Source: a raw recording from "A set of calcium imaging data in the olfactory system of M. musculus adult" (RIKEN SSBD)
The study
Two-photon GCaMP imaging in living adult mice of sensory neuron cell bodies, their axon terminals in glomeruli, and mitral/tufted cells. It compares activity during nasal airflow (natural breathing, artificial sniffing or continuous flow) and during odors at several dilutions.

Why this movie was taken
It is one of many recordings, and was not chosen for what it shows. It films mitral/tufted cells (dendrites in glomeruli, inferred) expressing GCaMP3 (brighter when calcium rises) in a tracheotomized mouse. Odor: butyric acid 1:100 (inferred from file label) for 12 s, with artificial sniffing, one cycle per 0.6 s (inferred). Stimulus times were not recorded; onset near 55 s is inferred from other sampled trials of the series. Both panels show the same 370 x 24 µm strip, 0.66 µm per pixel. Top: gray fluorescence, lightly smoothed. Bottom: dF/F against the 48-53 s mean, 4 µm blur; black no change, red +30%, yellow +80%, white +150% or more, blue -25%, cyan -50%. Frames are 0.102 s apart, each the mean of 3 scans, covering 48.0-75.8 s of an 81 s recording. No motion or bleaching correction; detector offset not subtracted.

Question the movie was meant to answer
Does fluorescence in this strip change around the inferred odor period or with the sniff cycle, and if so where, when and in which direction?

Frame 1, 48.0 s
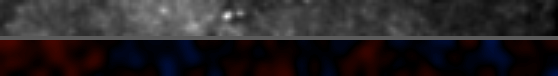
The dendrites of mitral and tufted cells, the output neurons of the olfactory bulb, are probably what fills this strip. Each cell normally sends one apical tuft into a single glomerulus, where axons of sensory neurons sharing one odorant receptor release glutamate onto it. Depolarization and spikes admit calcium, which brightens GCaMP3, while periglomerular and granule interneurons can suppress firing and lower calcium. The indicator's slow decay would blur signals repeating every 0.6 s. Because the mouse is tracheotomized, nasal airflow can be driven independently of its breathing. In other work, some sensory neurons also respond to airflow pressure, so sniffing alone may drive these cells before butyric acid adds receptor-specific input. At 370 µm, the strip could cross several glomeruli.

The network is now in its baseline period, about 7 s before the inferred odor onset, with no strong regional activation. Resting fluorescence is uneven, with a broad brighter zone beside a compact bright pair, perhaps a soma or thick dendrites; this reflects indicator amount and tissue density as much as resting calcium. Weak increases and decreases are interspersed, including a small dip in the close-up, and probably are mostly photon noise or slight motion. One frame cannot reveal sniff locking.

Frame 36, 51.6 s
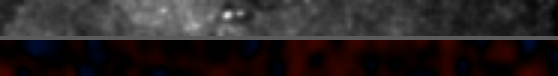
The mitral/tufted network stays at baseline over these 3.6 s: no dendritic region develops a calcium rise or fall that lasts. What does recur is a faint ripple near the 0.6 s sniff period, about 2% in amplitude across the strip and about 3% at the end beyond the broad brighter zone. The slight excess of increases at 51.6 s is probably one crest of it. In other work, mitral and tufted cells can lock to the sniff rhythm without added odor [PMC7378796], and airflow can excite sensory neurons. Here, however, the ripple rises at nearly the same moment along the whole strip, and the tissue itself rocks sideways by about 0.1 µm at the same period. Small sniff-linked movement is therefore at least as likely as neural activity.

This does not mean the cells are silent. Mitral cells often fire spontaneously in other recordings, and because this period helps define the reference, steady firing would read as no change.

The compact bright pair and broad brighter zone keep their relative brightness, apart from a brief sub-micrometre jog near 50.2 s, as expected of stable labelled structures rather than passing calcium transients.

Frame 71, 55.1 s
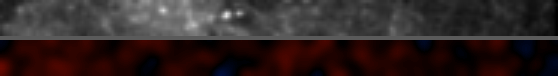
The mitral/tufted network reaches the inferred odor onset without a clear response. The faint 0.6 s ripple continues, and it accounts for most of the weak changes. At the end of the strip beyond the broad brighter zone, GCaMP3 crests near 52.7, 53.3 and 53.9 s at 4-8% above baseline, with dips between. These are successive sniff-period crests rather than a spontaneous burst. The broad brighter zone adds a small, slower rise of about 5% around 53.3-53.9 s.

At 55.1 s weak increases of about 2-6% cover most of the strip. Their timing and even spread fit the next crest of the same ripple, so they need no early odor excitation. A rise shared by so much tissue fits common airflow drive or small movement, whereas receptor-specific input should favor particular glomeruli. Delivery delay, synaptic recruitment and GCaMP3's slow rise could all postpone a visible odor response. A real one should outgrow the ripple and strengthen over the next second or so.

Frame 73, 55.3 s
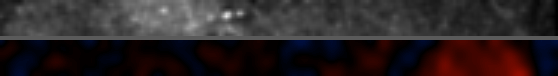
Mitral/tufted dendrites near the dim end of the strip, far from the bright pair, have probably just been excited together. GCaMP3 there is near baseline at 55.2 s, then about 10% higher on average one frame later, and nearly 20% in places, across a coherent domain some 60-65 µm long. That is within the usual width of a mouse glomerulus, and the domain widens toward one edge of the strip, as if the strip cut across a rounded structure. Near-synchronous glutamate release from convergent sensory axons, spread by dendritic coupling within the glomerulus, could produce such a fast, bounded rise.

Tissue outside the domain stays near baseline and the bright pair does not move, which argues against a bulk shift. The low resting signal amplifies noise, but not usually over so large an area.

The weak strip-wide increase at 55.1 s was gone by 55.2 s, as expected of a crest in the sniff-period ripple rather than early excitation. The new rise differs in being confined to one domain. Its timing fits the inferred odor onset, but one frame cannot separate odor drive from a spontaneous or sniff-driven burst.

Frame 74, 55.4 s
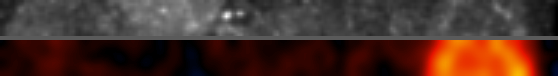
Mitral/tufted tufts in what is probably one glomerulus are being strongly recruited. In 0.1 s, GCaMP3 there climbs from about 10% to roughly 40-50% above baseline, and near 70% at the brightest points. The domain keeps nearly the same width, about 65 µm, as it brightens, so its dendrites charge up together rather than passing a wave outward. This fits shared glutamate input from convergent sensory axons, with dendritic coupling and spikes probably adding calcium. Noise is no longer a reasonable explanation.

The rise is somewhat larger near the domain's borders than in its middle, and thin processes now stand out in the raw fluorescence near the far border. These are probably labelled dendrites at the glomerular rim, although uneven resting signal also affects dF/F.

Tissue outside stays within about 7% of baseline, showing neither comparable excitation nor clear suppression. No similar rise appeared in the baseline frames, where the sniff-period ripple was only a few percent, so odor drive now looks likelier than routine sniffing, though a spontaneous burst remains possible until the signal proves sustained.

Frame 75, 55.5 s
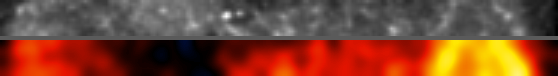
Mitral/tufted dendrites well beyond the first glomerulus are now excited too. Within 0.1 s, GCaMP3 goes from near baseline to about 25-30% above it across some 140 µm beside the first domain, possibly more than one glomerulus. At the opposite end it reaches about 35% and tapers off over some 70 µm. The first domain climbs to about 65-80%, still strongest near its borders.

The distant end rises together with the middle, so excitation is not simply spreading outward from the first glomerulus. More likely, separate sensory inputs reach threshold about 0.1-0.2 s later because they are weaker or slower. Butyric acid at 1:100 could plausibly recruit several receptor types, although a shared airflow component remains possible.

Between them, about 60 µm of the broad brighter zone stays near baseline in both dF/F and raw fluorescence. This gap, with the bright pair unmoved, argues against a bulk shift. Its cells may lack effective input or be held back by inhibition, but no clear calcium decrease shows suppression.

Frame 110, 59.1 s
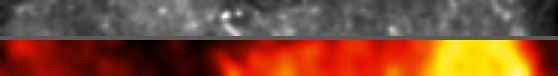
The mitral/tufted network is driven sniff by sniff. From 55.6 s GCaMP3 rises and falls every 0.6 s in all responding domains. On each cycle the first glomerulus swings by 20-40 percentage points. It crests near 90, 113 and 111% above baseline at 55.6, 56.2 and 56.8 s, then near 100% at 58.6 s, and never falls below about 65%. Each sniff probably delivers a fresh pulse of odor and glutamate, while GCaMP3's slow decay carries calcium over to the next.

The second sniff is the strongest everywhere, with crests near 97% in the middle stretch and 81% at the distant end. A rising odor concentration or summing calcium could explain this. The later domains then weaken faster: by 58.0 s their crests are about 60% and 45%. Receptor adaptation, presynaptic inhibition or local interneurons could contribute. Even within a sniff the first glomerulus leads the others by just under 0.1 s. In other work, inhalation-linked responses also differ in latency among mitral and tufted cells [PMC6597857].

The broad brighter zone jumps to about 34% on the second sniff, then returns to a rippling 5-13% without suppression. A curved process beside the bright pair pulses too, so it probably belongs to a responding cell.

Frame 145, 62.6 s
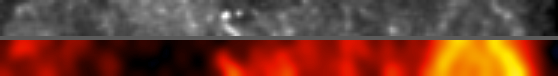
The sniff-locked drive continues unbroken while the most strongly driven glomerulus adapts slowly. GCaMP3 in the first domain still swings every 0.6 s, and its crests slip from about 99 to 84% above baseline, its troughs from about 64 to 52%. Averaged over whole sniffs, it falls from about 81 to 70% in small steps, with no sudden drop. Mitral/tufted cells there probably fire less per sniff, through receptor adaptation, presynaptic inhibition or local interneurons; the movie cannot separate these.

The domain's borders stay slightly higher than its middle and follow thin processes visible in raw fluorescence. These may be thicker dendrites holding more calcium than the fine tuft inside, though uneven resting signal could also produce the ring.

The middle stretch pulses between about 25 and 60%, its cycle average easing from about 45 to 38%, and the curved process beside the bright pair averages about 45%. The distant end pulses between about 16 and 53% and does not weaken at all. The unequal trends argue against a shared loss of airflow or focus. The tissue has slid sideways by less than 1 µm since odor onset, too little to make these swings. The broad brighter zone ripples weakly, without sustained suppression.

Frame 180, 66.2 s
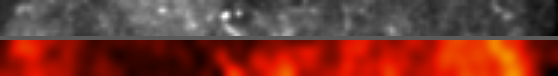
Each sniff still drives the responding domains, and only the first glomerulus keeps adapting clearly. Its GCaMP3 crests slip from about 83 to 75% above baseline and its troughs from about 49 to 42%, so the average per sniff falls from about 70 to 61%. The low reading at 66.2 s is the bottom of a sniff cycle, not a new stage of adaptation. The far border remains highest, while the near border hardly stands out.

The middle stretch keeps pulsing between about 23 and 55% and the distant end between about 20 and 55%, with almost no change in average, so waning odor delivery or shared airflow is not the simplest explanation for the first glomerulus. Its sensory neurons may adapt more because they are driven harder, or their terminals may receive more feedback inhibition. In other work, glutamate input to mitral and tufted tufts itself adapts in some glomeruli and not in others [PMC8059884], so the decline could begin before the synapse. The curved process beside the bright pair also pulses, at a slightly lower average near 35%.

Odor delivery has evidently not ended, because every sniff still evokes a rebound. The broad brighter zone shows only its weak ripple, still without suppression.

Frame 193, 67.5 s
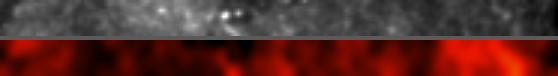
Two more sniffs drive the network before the odor response begins to end. GCaMP3 in the first glomerulus rebounds from about 42% above baseline at 66.2 s to 75% at 66.4 s, dips to about 42% at 66.8 s and crests again near 72% at 67.0 s. The middle stretch and distant end each crest about 0.1 s later, near 66.5 and 67.1 s, at about 40-45%. The order and the 0.6 s spacing repeat those of every sniff since onset, as expected if each inhalation reaches threshold sooner in the first glomerulus. Such a consistent lag between neighbouring domains is not what a shared tissue movement would give.

After 67.0 s the pattern breaks. The first glomerulus should have turned upward again by 67.4-67.5 s and stood near 60%, but it keeps falling to about 27% at 67.5 s, with the middle stretch and distant end at about 13-14%. The missing sniff response favors odor offset, about 12 s after onset, with calcium and GCaMP3 decaying over roughly half a second. The broad brighter zone stays weakly raised, near 7%.

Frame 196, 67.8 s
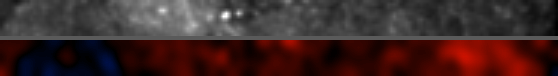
The odor-driven excitation is ending, because mitral/tufted dendrites now miss a whole sniff response. After twenty regular pulses, the first glomerulus should have crested near 67.6 s and the other domains near 67.7 s. Instead, GCaMP3 declines steadily from about 27 to 17% above baseline in the first glomerulus and from about 13 to 7% in the middle stretch. The curved process beside the bright pair also dims. This favors odor offset over another trough, and the remaining signal in the first glomerulus is probably calcium and indicator still decaying from a higher level.

The distant end falls fastest, from about 14% above baseline to just below it by 67.8 s, averaging 1-2% below over some 60 µm and about 6% at the lowest points. Inhibition outlasting the odor could silence spontaneous firing there and lower resting calcium. However, this dip occupies only one frame and is no larger than the baseline ripple, so it cannot yet be called suppression. The adjacent broad brighter zone stays weakly raised, at about 7-12%, and the bright pair does not shift.

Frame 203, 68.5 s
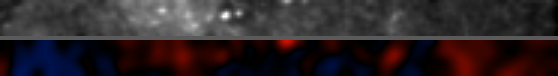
The mitral/tufted network is now relaxing after the odor. No domain rebounds over 0.7 s, longer than one sniff cycle, which strengthens the case for offset. GCaMP3 in the first glomerulus falls from about 17 to 7% above baseline, fastest before 68.0 s, as expected when input stops and calcium and indicator decay. The middle stretch and the curved process beside the bright pair are already near baseline.

At the distant end, the dip lasts through every frame, averaging 2-5% below baseline with patches near 8-10%, so it is not a one-frame fluctuation. A similar dip follows the odor in three further recordings of this strip, which makes chance unlikely. Interneuron inhibition or reduced sensory drive after the odor may be holding tonic firing below its earlier rate.

A simple sideways shift does not explain it: the bright pair stays put through the dip, and the slow slide of almost 1 µm since odor onset would hardly change this domain. A small focus change remains possible. The broad brighter zone falls to baseline at 68.0 s and rises again to about 9% at 68.3 s, while a compact structure at the strip's edge is brighter than before the odor, perhaps having slid into view.

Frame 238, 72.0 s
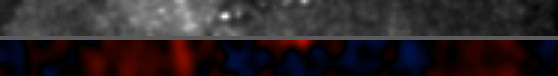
Mitral/tufted activity has largely returned to rest, except for one brief event in the broad brighter zone. There GCaMP3 climbs to about 16% above baseline at 69.4-69.5 s, nearly 20% in places, and is back near 5% about a second after it began. The rise covers some 60 µm, while its neighbours stay near baseline and the bright pair holds its position, so a local spontaneous burst is likelier than a sideways shift, though focus is not excluded. This zone hardly answered the odor, so its cells are not simply inactive.

The first glomerulus falls from about 7% to 2-3% above baseline by 69.6 s, with no odor-sized sniff pulses, only the faint strip-wide ripple. The distant end's dip shrinks to about 1% by 69.1 s and is essentially gone by 71.5 s, which fits tonic firing recovering from brief post-odor suppression.

A narrow process near the first glomerulus stays raised by about 7-12%, then fades at about 71.4 s, as does the edge structure. Persistent firing that stops, or a small focus change, could do this. At 72.0 s a sideways jolt begins: the bright pair shifts and edge structures exchange brightness. The narrow increase within the broad zone at that moment therefore should not be read as activation.

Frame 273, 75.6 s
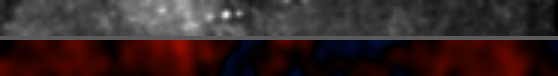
The mitral/tufted network stays near rest, with no return of the odor-sized response. The jolt that began at 72.0 s is over by about 72.4 s, when the bright pair is back within about half a micrometre of its earlier position.

The faint 0.6 s ripple runs across the strip again at 2-4%, much as before the odor and without the odor period's lag between domains. Small sniff-linked movement or weak airflow drive could cause it. On top of it, the first glomerulus creeps from about 3 to 6% above baseline, with crests near 8-10% around 75.5 s. The distant end rises to about 4% from 74 s onward, so its post-odor dip has not returned. The middle stretch hovers around baseline, often slightly below.

Resumed spontaneous firing could explain the first glomerulus, since the increase roughly respects its former borders. Slow focus drift is a serious alternative, because other tissue, including the weakly responsive broad zone, is raised by a similar few percent. The narrow increase in the broad zone fades, then recurs at 75.6 s with the pair steady; its cause remains unclear.

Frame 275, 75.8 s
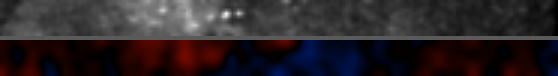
The mitral/tufted network stays near rest, and the weak increases of the previous note ebb. Within 0.2 s, GCaMP3 falls from about 8 to 3% above baseline in the first glomerulus and from about 6 to 2% at the distant end, while part of the middle stretch slips to about 4% below. These falls happen together and fit the downstroke of the strip-wide 0.6 s ripple, so they mark neither a loss of firing in one domain nor suppression of another. This weakens the case that the first glomerulus had resumed firing.

The broad brighter zone stays about 7-9% up while the bright pair holds its place, so slow drift or altered tonic activity remains possible there.

Overall, the clear result is domain-specific excitation, strongest in one glomerulus, that begins near the inferred odor onset, pulses with every 0.6 s sniff and ends about 12 s later. The first glomerulus leads its neighbours by about 0.1 s on each pulse. The distant end's small post-odor dip is probably real, though its cause is open.

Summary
Mitral/tufted cells extend apical dendrites into glomeruli, where sensory axons sharing one receptor excite them; interneurons restrain them, and GCaMP3 reports the resulting calcium. From 48.0 to 55.2 s no domain responded lastingly, and only a 2-4% ripple at the 0.6 s sniff period ran along the strip. At 55.3 s a roughly 65 µm domain, probably one glomerulus, brightened, reaching 40-50% above baseline at 55.4 s. The middle stretch and distant end followed by 55.5 s. All three then pulsed with each sniff, about twenty times. The second pulse was largest, near 113% in the first domain, 97% in the middle and 81% at the distant end. The latter two weakened most within 2 s, while the first domain declined gradually throughout. A curved process beside the bright pair pulsed too, but the broad brighter zone responded only weakly after a brief 34% peak. The last pulse came at 67.0-67.1 s, and the excitation then decayed within about a second. The distant end dipped by 2-5% and recovered by about 71.5 s. The broad zone rose alone to 16% near 69.4 s. Later changes were small; a jolt at 72.0-72.3 s was movement.

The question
Yes, with limits on cause. Fluorescence rises around the inferred odor period: the first domain from 55.3 s, the middle stretch and distant end by 55.5 s. Frames at 55.4 and 62.6 s show this against 48.0 s, and 68.5 s shows its loss. It also changes with the sniff cycle. During the odor every responding domain swings at 0.60 s intervals, in the first domain by 20-40 percentage points, from 55.6 to 67.1 s. Three further recordings of the strip show the same. The weak ripple before and after the odor is nearly synchronous along the strip and may be movement. The only lasting decrease is the distant end's small dip after offset, which recurs in the other recordings. Stimulus and airflow were not recorded and there is no odor-free control, so odor causation and absolute sniff phase are inferred.

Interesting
1. Staggered timing. The first domain leads the others by about 0.1 s at onset, and by 0.07-0.1 s on every later sniff, also in the other recordings. Stronger or higher-affinity sensory input could reach threshold sooner. I am confident of the lag, less so of its cause. Test at several concentrations, aligned to recorded airflow.

2. Unequal adaptation. Per-sniff averages at the distant end and middle drop sharply within about 2 s; the distant end then holds and the middle eases slightly, while the first domain declines steadily from about 97 to 57%. Receptor adaptation, presynaptic inhibition or local interneurons could differ between glomeruli; in other work glutamate input adapts unequally too [PMC8059884]. I am confident of the difference, not its mechanism. Test by imaging sensory terminals and mitral/tufted dendrites together, with GABA-B receptors blocked.

3. Post-odor dip. The distant end's decrease could be inhibition outlasting the odor and silencing tonic firing. Its recurrence in four recordings gives moderate confidence; a repeatable odor-linked focus change remains possible. Test with a calcium-insensitive reference label, blank trials and electrical recordings.

